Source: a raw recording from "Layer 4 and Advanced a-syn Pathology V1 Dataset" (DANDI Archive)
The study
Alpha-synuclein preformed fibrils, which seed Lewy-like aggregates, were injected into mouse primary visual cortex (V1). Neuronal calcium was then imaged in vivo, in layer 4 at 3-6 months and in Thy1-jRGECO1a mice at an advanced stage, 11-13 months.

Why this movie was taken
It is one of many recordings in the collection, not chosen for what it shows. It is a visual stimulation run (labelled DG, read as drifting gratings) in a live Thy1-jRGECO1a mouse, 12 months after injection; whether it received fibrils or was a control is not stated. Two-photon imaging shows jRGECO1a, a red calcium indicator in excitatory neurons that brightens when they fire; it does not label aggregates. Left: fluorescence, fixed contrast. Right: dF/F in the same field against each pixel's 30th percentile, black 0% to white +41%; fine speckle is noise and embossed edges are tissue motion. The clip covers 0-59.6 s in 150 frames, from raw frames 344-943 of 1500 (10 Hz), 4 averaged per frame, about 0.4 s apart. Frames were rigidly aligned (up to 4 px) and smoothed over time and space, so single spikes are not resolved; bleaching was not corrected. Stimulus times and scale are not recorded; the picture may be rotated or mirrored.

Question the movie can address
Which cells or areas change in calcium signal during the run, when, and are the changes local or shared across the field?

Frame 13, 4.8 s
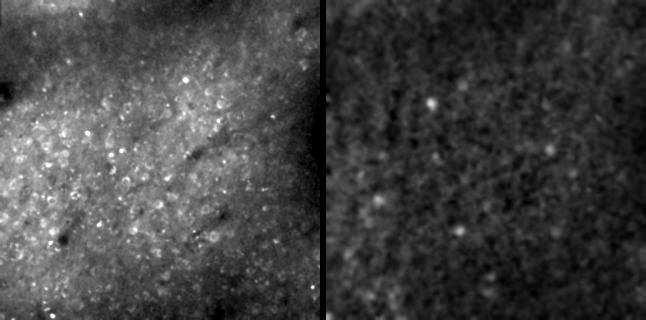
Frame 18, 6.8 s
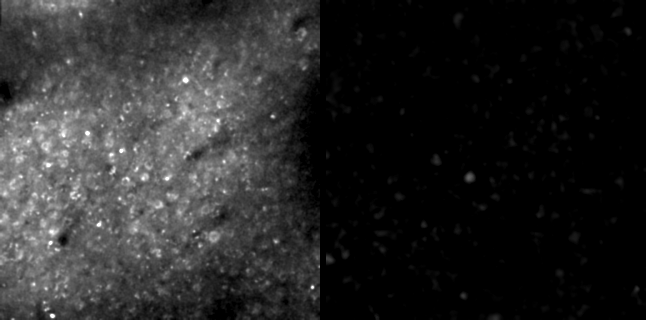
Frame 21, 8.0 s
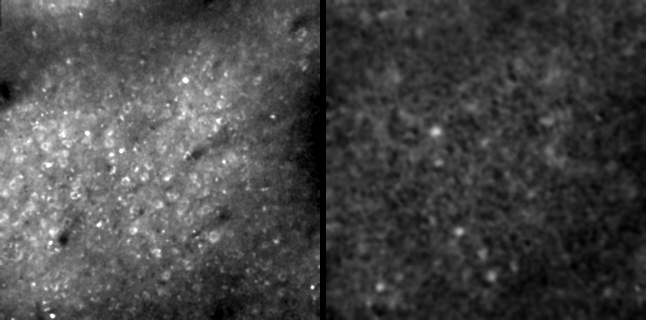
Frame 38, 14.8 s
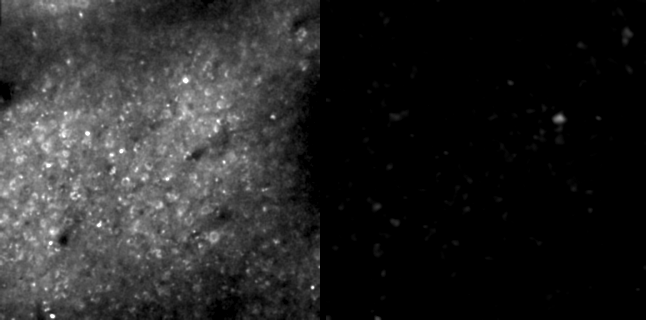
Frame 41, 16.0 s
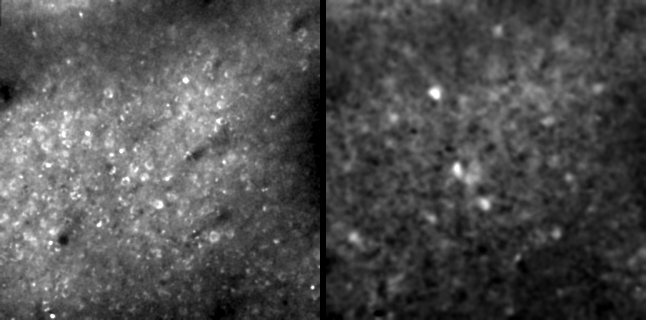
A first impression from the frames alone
A neuron that repeatedly stands out when the shared calcium signal has collapsed. Seen: the neuron that is almost the only signal at 38.8 s lies, by eye, at the same site as a spot at 15.2 s and a spot at 47.6 s, both in low phases. The tiny speck at 59.6 s, which the notes dismissed, is also there. A weaker signal appears at the same place at 1.6, 10.0 and 30.4 s. It is not obvious in the 6.8 or 23.6 s lows, so the link is not absolute. Inference: this could be a cell weakly or inversely coupled to the population, or one driven by blank or stimulus-off periods. The plain alternative is a bright structure that does not dim with the neuropil, so it stays just above its own baseline while everything else falls below. The notes' raw brightening at 38.8-39.6 s favours real firing there, but the 59.6 s speck may be only the passive effect.

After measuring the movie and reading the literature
A busy neuron, not proven to prefer dips
One nerve cell in a mouse's visual cortex lights up during or just after four of six dips in the whole field's brightness, but it is an active cell that also fires at other times, and one minute of film does not show that it prefers the dips.

What could not be tested comes first. Stimulus times, injection status and the other 900 of 1500 raw frames are missing, and the cell could not be found in the same mouse's other movies. Whether it answers stimulus offset, or has anything to do with fibrils, is untested.

What is seen is that the first reader's spots are one soma, within about a pixel of (65,142). Its raw fluorescence rises while the field is still low in three of six deep troughs: clearly at 39 s (534 to 704 units), weakly at 47 s, and in the clip's last frame at 59.6 s. At 7.2 and 14.8 s it dims with the field and peaks on recovery; at 22.8 s nothing happens. Image shift and sharpness are normal at all six. The passive explanation therefore fails, even for the 59.6 s speck.

A preference for troughs is not shown. Events follow four of six troughs within 0.8 s, but when all cells compete, some cell does as well in 35-41% of shifts, and without the 39 s trough the cell's own probability is 0.067. Stricter detection leaves three of six. The cell has 8 to 12 events in a minute, some at high field levels.

The best reading is weak coupling: raw correlation with the preceding field is 0.04, against a median of 0.48. That too leans on the 39 s event (0.18 without it), the clip's halves disagree (0.31, -0.23), and lower correlation partly comes with being active. Comparable cells number 3 of 38 active cells here, and appear in 2 of 5 other movies, one of them with a single cell in a noisy recording. That replaces an earlier, looser count.

Several results favour a timing preference. Nine of 12 events peak at or below median field; the field is low just before its events (p = 0.007-0.013), though this falls to 0.15 without 39 s. All six troughs fall at 2.8-3.2 s of an inferred 4 s cycle, and 11 of 12 events at 2.0-3.6 s (p = 0.008-0.024). Yet Rayleigh p is 0.18, and many cells are as strongly locked. I give the off-phase or onset rival 25%.

Processing matters. Averaging four frames and 1-2-1 smoothing blur timing by about 0.4-0.8 s, so firing in a trough and on leaving it are hard to separate. The per-pixel baseline and black floor exaggerate isolation, and the excerpt truncates the 59.6 s event. They cannot create the 30% raw rise at 39 s. Gamma inversion and clipping make amplitudes approximate.

No source paper was found. Weakly coupled 'soloists' are established, in the paper I opened for macaque V1 and V4. Nothing beyond an example is left as new.

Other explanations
(1) Cell driven by the stimulus-off phase or by the next onset, about 25%. The needed test, alignment to stimulus times, cannot be run. FOR: a component near 4 s is the strongest in 4 of 6 movies (4.06, 4.00, 4.00, 3.96 s) and second in the other two; 6 of 6 deep troughs fall at 2.8-3.2 s of a 4 s cycle; 11 of 12 target events fall at 2.0-3.6 s, Monte Carlo p = 0.024, interval shuffle p = 0.008 (Rayleigh-type shuffle 0.014). AGAINST: Rayleigh p = 0.18; 30 of 50 cells are more locked by R and 8 of the 38 other cells with >=6 events are at least as concentrated in half a cycle; its best period is 2.85 s.
(2) Passive bright structure that does not dim, under 3%: raw signal rises at 39, 47.6 and 59.6 s and dims at 7.2 and 14.8 s.
(3) Motion or focus, under 3%.
(4) Disease-related decoupling, about 1%: untestable, injection status not given.

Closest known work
Nearest opened: PMC13171287 (passages): macaque V1/V4 neurons range from soloists (weak population coupling) to choristers; soloists generally follow ON-OFF population transitions less. Same: a cell weakly tied to population lows. Differs: spikes, macaque, attention task. Nothing is left as new beyond one example in a mouse by calcium imaging.
PMC4449271, Okun 2015 (tried, not in the open collection): known here only through its citation in a check.
PMC6181368 (passages): Thy1-jRGECO1a V1 responses to gratings, half-decay 110-180 ms, so brief transients are expected; no trough-firing cells in the passages seen.
PMC8643497 (passages): fibril-seeded mice, raised whisking-related correlations in S1, none when stationary; different area and question.
PMC7224697 (search abstract only): population coupling and plasticity.

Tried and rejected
Passive structure and motion/focus: rejected. Additive screen light as sole cause of the dips: field change mostly scales with brightness, but the 23 s and 47 s troughs look additive, and clipped dark pixels limit the test; not excluded for those. An 8 s rhythm: field autocorrelation at 8.0 s is only 0.08. Soma-minus-ring lag correlation -0.34 (0 of 135 shifts lower): subtraction pushes most cells negative; without the 39 s event null p is 0.18-0.57 for subtraction factors 0.5-1. My earlier count of weakly coupled cells in 4 of 5 movies: withdrawn; it used loose events, which called all 441 cells in rec_16238614 active, and fell to 2 of 5 with noise-scaled events. Field matching by correlation with flips and rotations: peaks 0.10-0.11, against 0.09 for a different mouse.

